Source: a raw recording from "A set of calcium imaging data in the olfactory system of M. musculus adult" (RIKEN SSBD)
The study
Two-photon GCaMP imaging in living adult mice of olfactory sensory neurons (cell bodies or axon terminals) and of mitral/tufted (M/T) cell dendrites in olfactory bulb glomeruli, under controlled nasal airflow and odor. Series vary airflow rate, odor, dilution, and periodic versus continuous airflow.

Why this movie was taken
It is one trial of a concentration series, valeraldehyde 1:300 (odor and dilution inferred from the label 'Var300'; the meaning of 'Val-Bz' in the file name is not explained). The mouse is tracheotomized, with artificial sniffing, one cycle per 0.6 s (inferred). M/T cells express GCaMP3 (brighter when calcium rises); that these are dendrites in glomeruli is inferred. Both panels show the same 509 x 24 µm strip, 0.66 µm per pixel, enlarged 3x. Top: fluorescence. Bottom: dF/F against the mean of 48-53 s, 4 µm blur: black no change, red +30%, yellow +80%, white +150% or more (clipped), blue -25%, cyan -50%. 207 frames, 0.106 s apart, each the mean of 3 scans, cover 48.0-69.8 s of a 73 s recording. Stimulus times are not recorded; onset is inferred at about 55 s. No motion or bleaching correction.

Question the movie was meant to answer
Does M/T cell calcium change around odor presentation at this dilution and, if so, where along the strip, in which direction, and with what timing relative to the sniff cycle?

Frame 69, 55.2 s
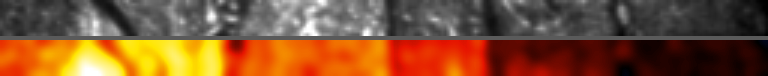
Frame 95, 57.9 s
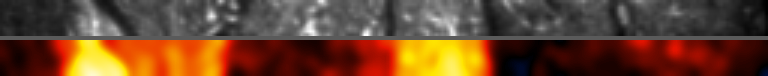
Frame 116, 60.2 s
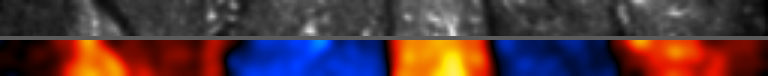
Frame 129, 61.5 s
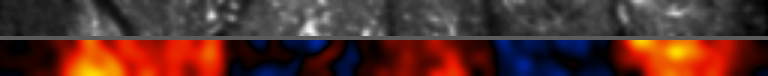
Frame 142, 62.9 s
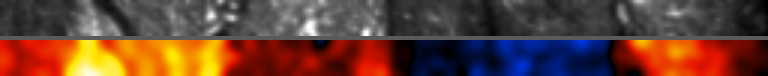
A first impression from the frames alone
The strongest early responder falls silent, then returns sniff by sniff: possible recovery from overdrive. Frames: these tufts have no clear pre-odor rhythm. They start one or two frames after their neighbour, reach 150% or more by 55.4-55.6 s, fall to about 15% by 57.5 s and stay near baseline until about 62 s. They then re-excite in sniff-locked pulses that grow to about 100% at 65.7 s and persist to 69.8 s. Slow GCaMP3 decay cannot make a silent gap followed by growth. The notes offer lingering odor or network activity. A more specific inference is that valeraldehyde at 1:300 overdrives high-affinity sensory axons, or their terminals, by depolarization block, adaptation or presynaptic inhibition, and that a falling odor level during washout brings transmission back. The largest, most transient territory would then be the most sensitive one, and its silence would not mean lack of input. A true network off-response would look similar.

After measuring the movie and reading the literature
Odor-excited glomerulus falls silent, returns near odor's end
In one trial from one mouse, one of six patches in the brain's first smell relay responded strongly to about three sniffs of a strong odor, went quiet for about four seconds, and then came back sniff by sniff around the time the odor seems to have ended.

What could not be tested comes first. There is one trial and no other dilution, blank, odor trace or axon recording, so the cause of this event is open and nothing here shows it repeats.

What is seen is clear. In one of six territories (G1, at the left edge), M/T dendrite calcium has no sniff rhythm before odor. It joins the response one to two frames after its neighbor G2, is strongly driven for three sniffs, then decays with a time constant near 0.5 s. For about four seconds it is silent: brightness away from G2 is 1.015 times its pre-odor value, after a peak of 5.2 times, and the sniff ripple is no larger than before odor, although the same measure finds strong ripples in G2 and G4. It returns from 61.86 s in one pulse per sniff, in all eight sub-blocks tested, and builds over about five sniffs to a plateau lasting to the end of the excerpt.

Odor timing is inferred from a single territory. G4 pulses steadily, gives a smaller last pulse at 61.02 s and collapses. If that marks odor end, G1's silence lay within the odor and its return began 1.4 sniff cycles after the last odor sniff.

Two explanations fit about equally. Sensory input to G1 may fail at high odor and recover as odor falls. Or inhibition may silence G1 during odor and lift afterward: three of six territories, G1, G2 and G3, rise above their falling trends at the same sniff, but G5 remains depressed and G6 does not step up. Baseline calcium argues against block of the M/T cells themselves (inference).

Several measurements go against the first reader's version. G1 was not the first responder, so its being most sensitive is unsupported. Its late pulses neither fade nor shift in phase, as continuing washout would predict. G6, which also peaks and falls, re-emerges near 57.4 s with odor apparently still on. A second stimulus near 61.5 s cannot be excluded, because the label is unexplained. Averaging, motion and leak do not produce the gap; leak explains most of the reader's residual 15%.

The nearest paper I opened, PMC11908152, shows that output of sensitive M/T glomeruli often falls at high concentration and models this by inhibition. What remains is a time course in one glomerulus: overshoot, silence, and sustained sniff-locked return. A closely titled paper, Lecoq 2009, and the probable source could not be opened. I call it a new case of a known kind.

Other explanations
1. Inhibition within the bulb (presynaptic or lateral), released at odor end: about 37%, not distinguishable from the best guess. FOR: in the sniff starting 61.42 s, 3 of 6 territories rise above their falling trend by 15-22 points (G1, G2b, G3) and by 59-107 two sniffs later; G3 had sunk to -21%. Published M/T work favors inhibition for non-monotonic sensitive glomeruli. AGAINST: G5 rises only 10-12 points above trend and stays near -16% after odor, G6 does not step up; G1 and G4 were co-active for three sniffs; G6 returned while G4 was strong. The abstract in a check found little evidence for lateral inhibition behind M/T suppression.

2. Network off-response needing no residual odor: about 12%. FOR: timing. AGAINST: sustained sniff-locked train for 8 s rather than a brief rebound. The lack of fading is compatible with it.

3. A second stimulus or odor switch near 61.5 s: about 9%. FOR: 'Val-Bz' is unexplained, and G4 stops as others step up. AGAINST: Var300 names one odor; G1 rises slowly; G1 answered the first odor too.

4. Airflow-driven (mechanosensory) input unmasked: about 3%. FOR: steady phase 0.85 near G5's 0.75-0.78. AGAINST: no G1 airflow rhythm before odor.

5. Imaging or processing artefact: about 2%. Shifts are below 0.4 um and 8 of 8 sub-blocks return.

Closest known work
Nearest that I opened: PMC11908152 (passages). M/T glomeruli in awake mice; nearly half increase then decrease with concentration, more so in sensitive ones; modelled by intra- and interglomerular inhibition. Same: strong odor can lower output. Differs: it compares concentrations, says the drop is not rapid adaptation, and the passages read show no return after odor. Left as new: only the time course in one glomerulus (overshoot, silence, sustained sniff-locked return), in one trial.

Others opened, passages only: PMC8059884: glutamate onto M/T dendrites with transient, facilitating, suppressive, biphasic and prolonged patterns. PMC6397952: some M/T cells respond to concentration decrements per sniff; spiking of single units. PMC3578271: transient OFF responses in juxtaglomerular neurons. PMC6045664: Ano2 proposed to limit receptor-neuron spikes at high odor through sodium-channel inactivation. PMC9925048: locust receptor-neuron offset motifs, inhibited rather than excited first. PMC4585128: peripheral glomerular habituation lasting minutes, too slow. PMC8474650 (abstract and introduction): adaptation in bulb output.

Not in the collection: PMC6666444 (Lecoq 2009, 'Peripheral adaptation codes for high odor concentration in glomeruli'), PMC3098702, PMC2269541. By its title Lecoq 2009 could contain the nearest result. Fly-larva depolarization block is a recalled lead that a check did not find.

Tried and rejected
Could processing create it? Three-scan averaging and smoothing blur about 0.1 s and a few um, far short of a 4 s gap; the strip is a single plane, not a projection. Excerpting hides what came before 48 s and after 69.8 s, so the end of the return is unseen and earlier stimuli cannot be excluded. Black level inflates percentages but not the ordering; in G1 no pixel is clipped at zero. Clipping at 150% hides the true peak in the color panel only. No duplicate frames; 0.03% of gray pixels saturated.

Rejected: residual gap signal as weak G1 activity (leak from G2); slow indicator decay as the cause of the return (growth follows about 4 s at baseline). Corrected from my first draft: the return is 1.4 sniff cycles after G4's last pulse, not within one; the dark regions are not flat; suppression lifts clearly in 3 of 6 territories, not generally. Phase shift as a sign of falling odor: none in G1; ambiguous in G6. Deconvolved drive uses an approximate 0.4 s constant and is relative.

